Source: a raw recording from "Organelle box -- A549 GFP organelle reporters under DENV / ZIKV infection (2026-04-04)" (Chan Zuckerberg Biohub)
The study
Live human A549 lung adenocarcinoma cells, each well carrying one GFP-tagged organelle marker (seven in all), are imaged uninfected or after dengue or Zika virus was added. For this marker there is one well per condition: control C1 (8 fields), dengue C2 (8), Zika C3 (9). Fields of one well may overlap and are not independent replicates.

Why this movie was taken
It is one field of the Zika well, C3, from a systematic collection; it was not chosen for what it shows. Left: GFP-tagged NCLN, a marker for endoplasmic reticulum, as a maximum projection that may not span the whole cell depth (gamma 0.7, fixed contrast, brightest parts can saturate, reduced in size). Right: label-free phase, one plane, of the same field. Spinning-disk confocal, 0.352 µm per pixel. Five frames at 0, 6, 12, 18 and 24 h after the first; filming began a few hours after virus addition, exact delay and dose not given. No channel reports which cells are infected. Cells can move, divide or detach unseen between frames. Bleaching, drift and focus are not corrected.

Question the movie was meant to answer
Do the distribution and brightness of the NCLN signal, and the shape and number of cells, change over 24 h in the Zika well, and how does this compare with the control and dengue wells?

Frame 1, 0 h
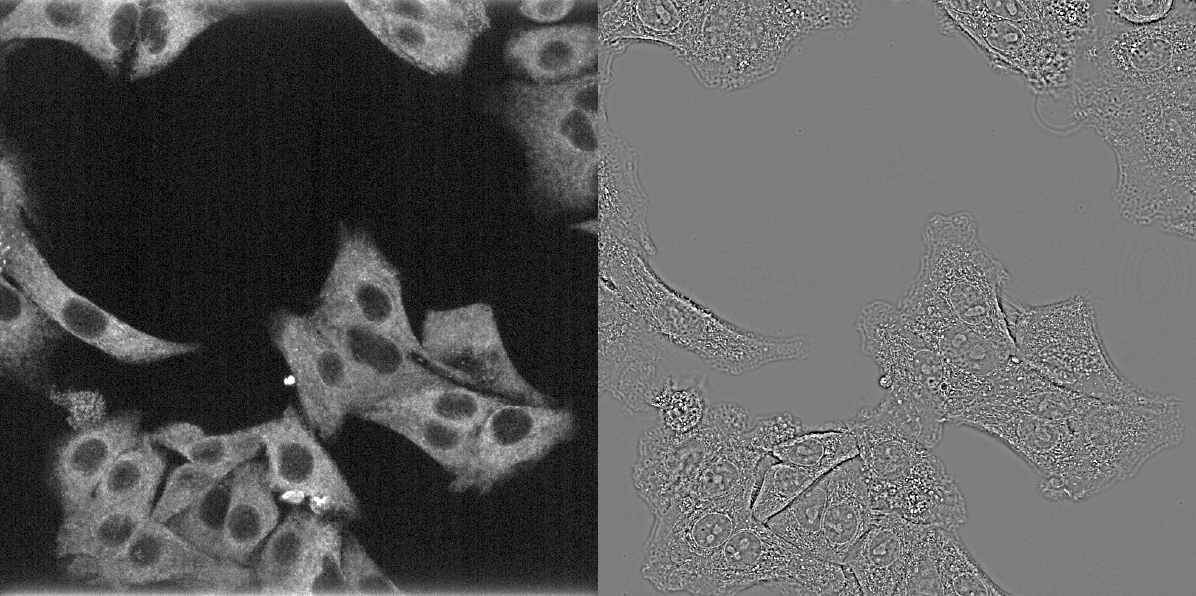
These A549 epithelial cells carry GFP on NCLN (nicalin), an endoplasmic reticulum membrane protein. In other work, NCLN is found with NOMO and TMEM147 in a complex that joins the Sec61 translocon as multi-spanning proteins are inserted into the membrane [PMC7505659]. Zika virus works at this same membrane: its genome is translated at the ER as one multi-spanning polyprotein, and its replication compartments form as invaginations of the ER, often gathered beside the nucleus [PMC10754076]. NCLN is used here as a marker of that membrane; nothing in the movie tests whether the virus needs NCLN itself. The experiment asks whether this takeover redistributes or dims NCLN, and whether cells then change shape or are lost.

At this point, a few hours after virus addition, the ER looks ordinary. NCLN fills the cytoplasm as a fine, nearly even meshwork, is excluded from the oval nuclei, and fades toward the thin lamellae, which phase shows extending beyond the clear NCLN signal. No cell has an obvious compact NCLN mass beside its nucleus. The cells are flat and spread, in islands with bare substrate between them, although the central and lower islands already touch at one corner, and their nucleoli are distinct. One rounded, granular cell beside the lower island may be dying or detaching, and the intense clumps at cell edges are probably debris. Neither identifies infection; cells could already be infected without visible ER remodelling.

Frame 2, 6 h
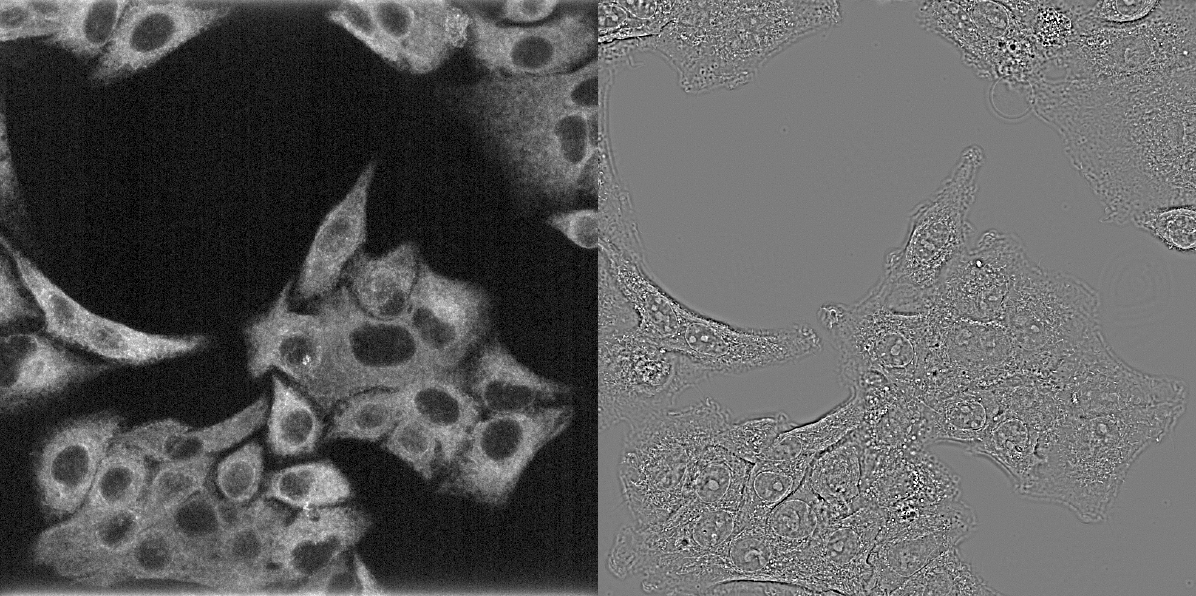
The cells are still migrating and probably proliferating, while the ER in a few of them has become less even. The central island has gone from about seven nuclei to about ten and presses more closely against the lower island it already touched; two small neighbours on its lower side could be daughters, but no division was caught, and immigration is possible. The long spindle cell at the side now holds two nuclei where one was seen, which also suggests an unseen nuclear division or a second, overlapping cell. One cell has stretched into a new spindle at the central island's tip.

NCLN now gathers beside a kidney-shaped nucleus at the central island's outer edge, and fills a rounded area beside an off-centre nucleus in the cell next to it. A third cell, flat against the side spindle, holds brighter NCLN next to a large nucleus. Elsewhere the meshwork still surrounds smooth, oval nuclei. Zika packs remodelled ER on one side of the nucleus in A549 cells too [PMC13288479], so these may be early infected cells; in HeLa cells such masses became common only from about 16 h after infection [PMC10754076], so this would be early. Cell thickening, which stacks more ER in a projection, or recent division could look similar.

NCLN shows no general dimming. The granular cell beside the lower island has left its earlier position. A similar granular body, about 20 µm away, now lies over the bright NCLN of the third cell, so that cell's mass may partly belong to material lying on top of it.

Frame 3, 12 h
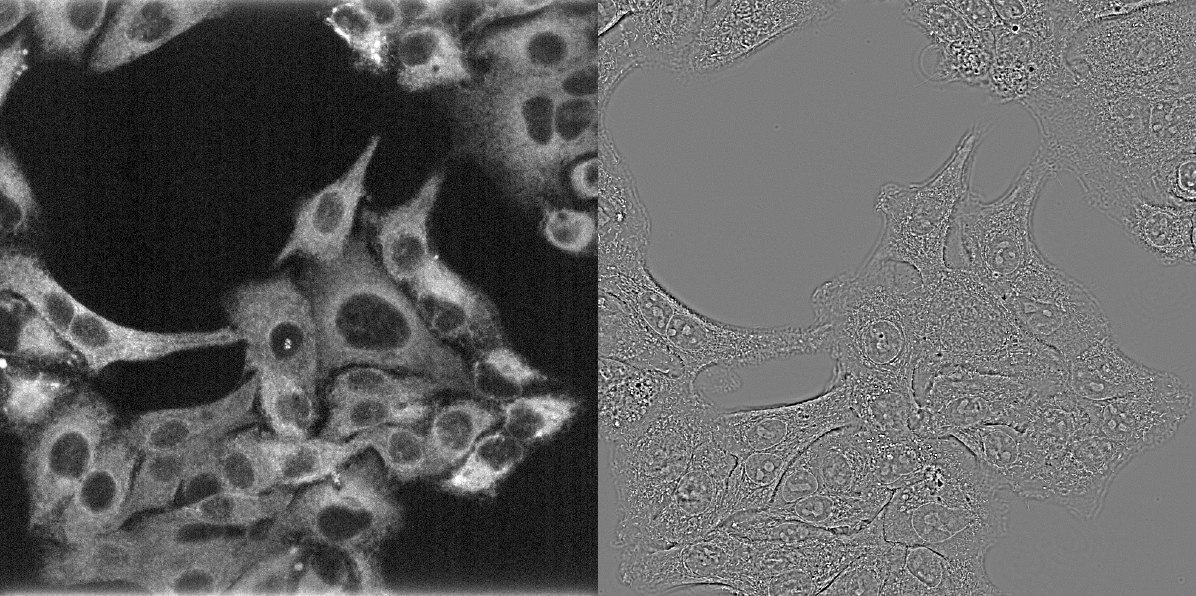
The ER is becoming lopsided in more cells, while most of the population still grows and spreads normally. Along the central island's outer edge, at least four cells now hold NCLN as a dense mass on one side of the nucleus, leaving only a thin rim around the rest. Phase shows broad, flat lamellae beyond these masses, so the ER appears to have drawn inward without the whole cell rounding up. This fits the packing of ER membranes into Zika replication sites, and the cell with the kidney-shaped nucleus probably kept its mass from 6 h. Its neighbour, suspected then, now appears more even, which weakens that case.

Beside the side spindle, one flat cell still has dense NCLN next to its nucleus. The cell below it is bright and spotted with NCLN but coarsely granular in phase, so its brightness is as likely to mean a thickened or dying cell as a replication site. At the upper colony's edge, cells with granular cytoplasm carry unusually bright, clumped NCLN along their borders.

Two of the lopsided cells lie nucleus to nucleus with their masses facing apart, as recent daughters might, so division or migratory polarity could contribute. The large-nucleus cell keeps an even meshwork.

The central and lower islands now join broadly, and the spindle cell at the side has reached them. NCLN is redistributing, with no general loss.

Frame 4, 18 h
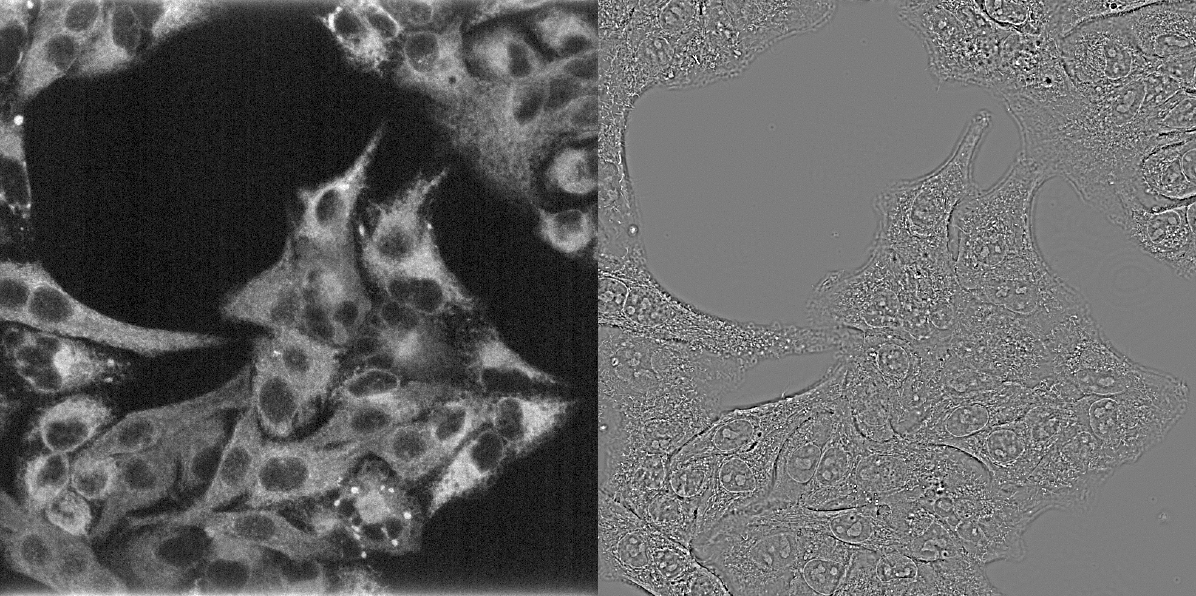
The population is still growing, while nuclei and ER become severely abnormal in a few cells. The cell whose even meshwork surrounded a very large nucleus, about 26 by 19 µm at 12 h, is gone. In its place lie two dim, flat cells, each with a soft central patch of NCLN and several small, round NCLN-free compartments around it; phase gives at least one of these a smooth outline like a small nucleus. The large, probably polyploid cell therefore probably went through an unseen, faulty division that split its chromosomes among many small nuclei. Zika and dengue can cause multipolar spindles in other cell lines [PMC5303270], but large A549 cells may also divide badly without virus.

Near the spindle cell, two cells with large round nuclei have given way to a cluster of four smaller, compact cells, so both probably divided unseen. These small cells hold dense NCLN, two of them mainly on one side of the nucleus. That shows how recent division and incomplete spreading can imitate viral ER packing.

Two other cells also look abnormal. Beside the spindle cell, one has a bright NCLN mass pressed against a dark, lobed area; it probably continues the cell with dense NCLN seen there at 12 h, and nucleolus-like bodies in phase suggest that the dark lobes are nucleus. In the lower island, another has a central NCLN mass ringed by dark spaces and bright blobs; some of these spaces have smooth outlines in phase, one with a nucleolus-like body, so they are more likely small nuclei than ER-derived vacuoles. The first resembles Zika's one-sided ER packing; the second could equally follow a failed division or be dying.

Cells at the central island's outer tip keep their lopsided NCLN, making brief post-division asymmetry less likely there. NCLN is at most slightly dimmer overall, with no selective loss.

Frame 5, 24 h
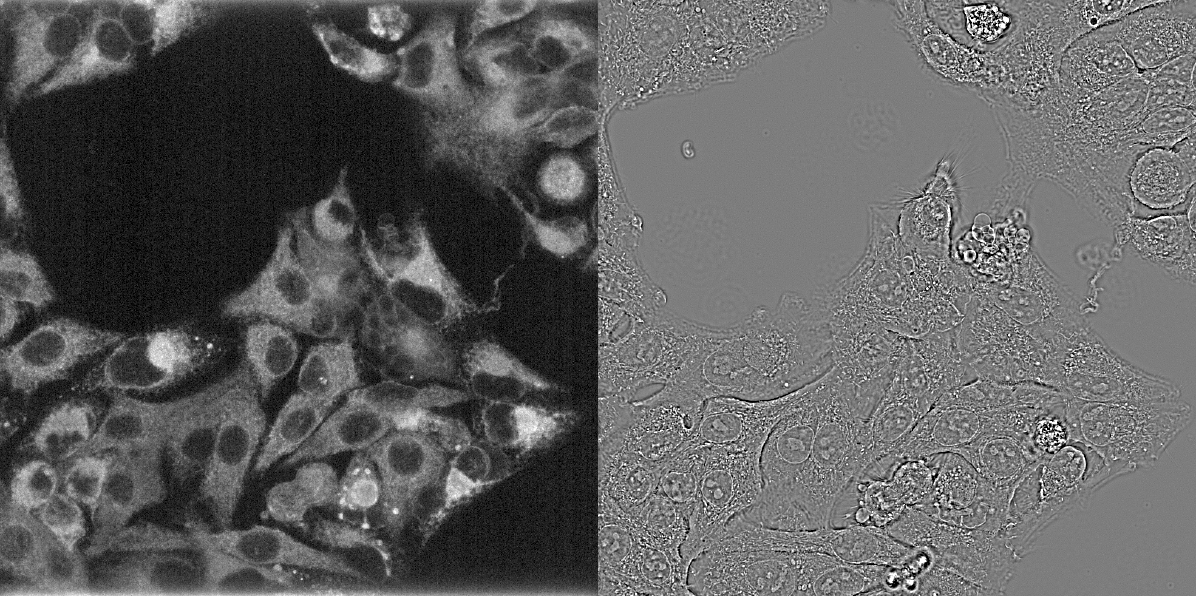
The population has moved from ER reorganization into visible cell death. Phase shows several granular, blebbing cells that were not evident at 18 h: one at the central island's tip keeps only faint NCLN, while a lobed one in the lower island still holds NCLN. The blob-ringed cell beside it has contracted and rounded, so it is probably dying too.

In surviving cells the ER packs more tightly. Near the former spindle cell, one cell carries a compact NCLN ball about 12 µm across that indents a large nucleus, with a thin NCLN rim around the rest; it may be the 18 h candidate, displaced. The pair of cells at the central island's outer tip, one-sided since 12 h, has now condensed NCLN into smaller, brighter masses still facing away from each other. The cell with the kidney-shaped nucleus also keeps its mass, where it has been since 6 h. Persistence over 12 to 18 h argues against a passing effect of division and fits one-sided Zika replication sites, which other work has seen in A549 cells [PMC13288479], though general ER stress or stable polarity could contribute. The four small cells also remain compact and lopsided, weakening the recent-division explanation for them. The two cells with many small nuclei keep a soft central NCLN patch without a compact mass.

Many neighbours keep an even meshwork, and one smooth, round cell with no visible nuclear gap is probably in mitosis. NCLN is redistributed, with marked loss only in single dying cells; no signal here identifies infected cells.

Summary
NCLN is an ER membrane protein linked in other work to insertion of multi-spanning proteins. Zika translates its polyprotein at this membrane and remodels it into replication sites. At 0 h, flat A549 cells carried an even NCLN meshwork around smooth nuclei. By 6 h the central island had grown from about seven nuclei to about ten, and a few cells held lopsided ER. By 12 h several cells at its outer edge concentrated NCLN beside the nucleus while their lamellae stayed spread, so the ER reorganized before the cells rounded. At 18 h the population was denser, probably through unseen divisions; one cell with a very large nucleus had been replaced by two cells with many small nuclei, probably a faulty division. By 24 h the one-sided masses at the outer edge had persisted for at least 12 h and some had condensed, one ball about 12 µm across indenting a nucleus, alongside blebbing and contracted cells, even-meshwork neighbours and a probable mitosis. The sequence fits viral ER remodelling spreading unevenly through the population. None of the clearest one-sided cells was seen to die, so a path from ER packing to death is not shown, and infection was never measured.

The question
NCLN distribution changes clearly: even at 0 h, lopsided in some cells from 6–12 h, and compact in several at 24 h. The share of cell area more than twice as bright as the field's typical cell signal rises from about 1% to 8%. Typical NCLN brightness falls by about a fifth over 24 h, but three control fields fall by about 10–25%, so this is not a Zika effect; bleaching or crowding could explain it. Stacked ER, cell thickness and saturation prevent equating the bright masses with more NCLN protein. Shape diverges, with spread cells persisting beside compact cells (18 h) and blebbing ones (24 h). Cell number rises to 18 h, then levels off as death appears; migration and unseen division or detachment prevent an exact balance.

Compared with other wells, the three control fields keep a mostly even meshwork: their very bright share is only about 1–2% at 24 h, counted nuclei reach roughly 1.7 to 2.2 times the starting number, and blebbing death is scarce, although an occasional control cell is also one-sided. A second Zika field shows the same compact masses (about 10% of cell area) and more death. One dengue field reaches about 6% with blebbing death but fewer compact masses. The comparison therefore supports a difference from control, shared in part by dengue, but with one well per condition it cannot separate virus from well effects.

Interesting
1. *Dying cells differ in retained NCLN.* At 24 h one blebbing cell is nearly NCLN-negative, while a lobed one keeps its signal. This could reflect membrane rupture versus apoptosis, or different stages of one process. Low confidence, as cells may leave the projection. Test with caspase-3 and membrane-permeability dyes at short intervals.

2. *Many ER masses occur at island edges and last.* The same outer-tip pair is one-sided at 12, 18 and 24 h, and the kidney-nucleus cell from 6 h, which suggests greater viral access or migratory polarity at edges; interior cells may simply be flatter. Moderate confidence in the pattern, low in its cause. Map NS3 or double-stranded RNA against edge distance in infected and uninfected islands.

3. *A giant nucleus gives way to many small ones.* Between 12 and 18 h a nucleus about 26 µm long is replaced by two cells with several small nuclei. Zika and dengue can produce multipolar spindles in other cells [PMC5303270], but control A549 fields also contain cells that look multinucleate. Moderate confidence in the event, low in a viral cause. Test with a chromatin marker at short intervals in all three wells.

4. *A bright clump rides with one cell.* It lies at a cell's outer edge at 0 h, within a nuclear outline at 6 and 12 h, beside a nucleus at 18 h and within an outline again at 24 h. If it is one object, it is more likely debris on or inside the cell, above the nucleus in projection, than part of the nuclear envelope. Low confidence; test with z-stacks and a lamin marker.

